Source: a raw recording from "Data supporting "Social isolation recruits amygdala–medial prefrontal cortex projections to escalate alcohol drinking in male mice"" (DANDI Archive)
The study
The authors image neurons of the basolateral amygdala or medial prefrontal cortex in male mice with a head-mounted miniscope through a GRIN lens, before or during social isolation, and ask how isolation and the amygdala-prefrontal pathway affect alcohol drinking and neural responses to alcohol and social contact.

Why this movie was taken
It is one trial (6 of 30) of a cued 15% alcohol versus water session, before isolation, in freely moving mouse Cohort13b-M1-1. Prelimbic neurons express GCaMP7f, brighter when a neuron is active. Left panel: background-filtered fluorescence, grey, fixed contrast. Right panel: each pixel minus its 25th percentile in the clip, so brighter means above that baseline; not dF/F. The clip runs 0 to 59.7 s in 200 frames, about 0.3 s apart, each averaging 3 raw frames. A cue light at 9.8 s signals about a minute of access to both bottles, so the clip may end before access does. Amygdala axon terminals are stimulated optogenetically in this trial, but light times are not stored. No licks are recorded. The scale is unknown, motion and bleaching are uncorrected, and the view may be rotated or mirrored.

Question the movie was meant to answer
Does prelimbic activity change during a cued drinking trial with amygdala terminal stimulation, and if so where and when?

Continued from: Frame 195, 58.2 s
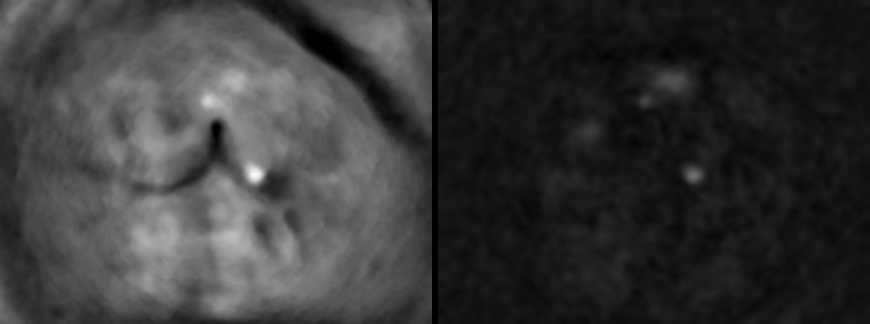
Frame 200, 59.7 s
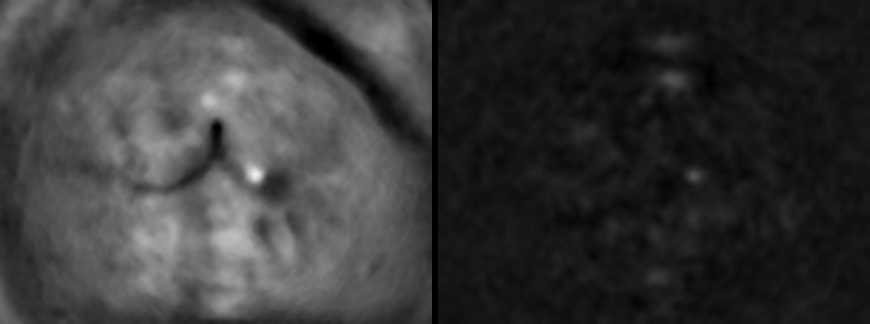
The two recently recruited prelimbic sources stop building calcium almost at once, so the last visible shift in activity is also short and local. GCaMP7f signal peaks near 58.5 s both in the broad patch toward the thick trunk and on the concave side of the curved arm; by 59.7 s each has fallen to about 60% of its peak, the second looking faint because it was weaker throughout. The stem-tip cell also fades as its neighbour weakens, so ended firing explains its loss better than background filtering. The burster keeps clearing calcium with no new burst.

Two fainter sites emerge from 58.8 s and persist: one beyond the broad patch, the other near the edge of the view below the fork, probably weak firing in out-of-focus cells.

Across the clip, prelimbic activity changes in small, shifting groups of cells, with no mass recruitment; a diffuse rise in the neuropil would be hidden by the background filtering. The burster is active before and after the cue, and without stimulation or lick times, none of this can be assigned to amygdala input or drinking.

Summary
Prelimbic pyramidal neurons and interneurons receive excitatory amygdala input, and GCaMP7f reports the calcium that enters when they fire. Throughout the clip, visible activity stayed sparse and passed among small, shifting groups of cells. One neuron beside the shorter vessel arm dominated. It burst before the cue, more weakly at 4.5 s and strongly at 6.3 to 6.6 s, and cleared that calcium through cue onset at 9.8 s until about 15 s. A broad patch beside it peaked at 11.7 s, and another blurred group was active at 12.6 to 17 s.

The burster fired again at 23.1 s, followed by a neuron near the far end of the curved arm at 23.4 to 24.0 s and a third on that arm at 25.2 s. Four other sites took over at 34 to 38 s and strengthened together at 39.6 to 40.8 s. The burster returned weakly at 48.6 to 48.9 s and strongly at 51.6 to 52.8 s. A stem-tip cell followed, then two diffuse sources at 57.6 to 58.5 s. A thin process lit up beside the burster's soma with its large bursts and not with the vessels, so it is probably a dendrite.

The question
The movie answers this partly. Prelimbic activity clearly changes, but locally: beside the shorter arm (6.6, 23.7 and 52.8 s), near the far end of the curved arm (23.7 to 24.6 s), at four separated sites (34 to 38 s and 39.6 to 42 s) and around the stem tip (53.4 to 59.7 s). No mass recruitment of cells follows the cue, and the active area is no larger after it than before. The earliest changes are the broad patch's rise at 11.4 to 11.7 s, in a site already active before the cue, and the blurred group's onset near 12.6 s. A diffuse field-wide response cannot be judged, because background filtering removes it.

The cause is not answered. The burster also fires before the cue, and stimulation and lick times are missing, so no event can be assigned to amygdala input, alcohol or water. Sparseness does not exclude an amygdala effect: in another study, stimulating rostral basolateral amygdala input altered firing in only about 20% of prelimbic units, some activated and some suppressed (PMC9803354). Dark patches do not establish inhibition; around the burster they come and go with its own brightness. Brightening along the vessels shows no sign of sideways movement and better fits blood volume or focus. Aligned, unfiltered trials with and without stimulation are needed.

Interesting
1. The burster twice fires a small burst, then a larger, two-step one 2 to 3 s later (4.5 then 6.3 s; 48.6 then 51.6 s). This could reflect slow excitability changes or repeated input. The pattern is clear, but two pairs could be chance, and the 23.1 s burst had no small one just before it. Burst intervals across all 30 trials, then patch recordings with synaptic blockers, would test this.

2. Its signal decays with a time constant of about 1.2 to 1.4 s after the small bursts but 2.4 to 2.9 s after the large ones, measured only where nothing is clipped. From the same brightness, a fall to one third takes 1.5 s after the 4.5 s burst but 2.5 to 3 s after the large ones. That suggests strained extrusion, indicator buffering or continued low-rate firing. Confidence is high in the difference and low in the mechanism. Slice recordings with known spike counts at several indicator levels would separate these.

3. Four separated sites are active together twice, first loosely at 34.2 to 36.0 s, then with renewed rises within about 1 s at 39.6 to 40.8 s, perhaps an ensemble sharing input. Their rises coincide more than time-shifted traces do and do not follow the vessels, but the sites were chosen after seeing them together, so confidence is moderate. Correlations across trials, aligned to behaviour and light, would test this; silencing amygdala terminals would test the input.

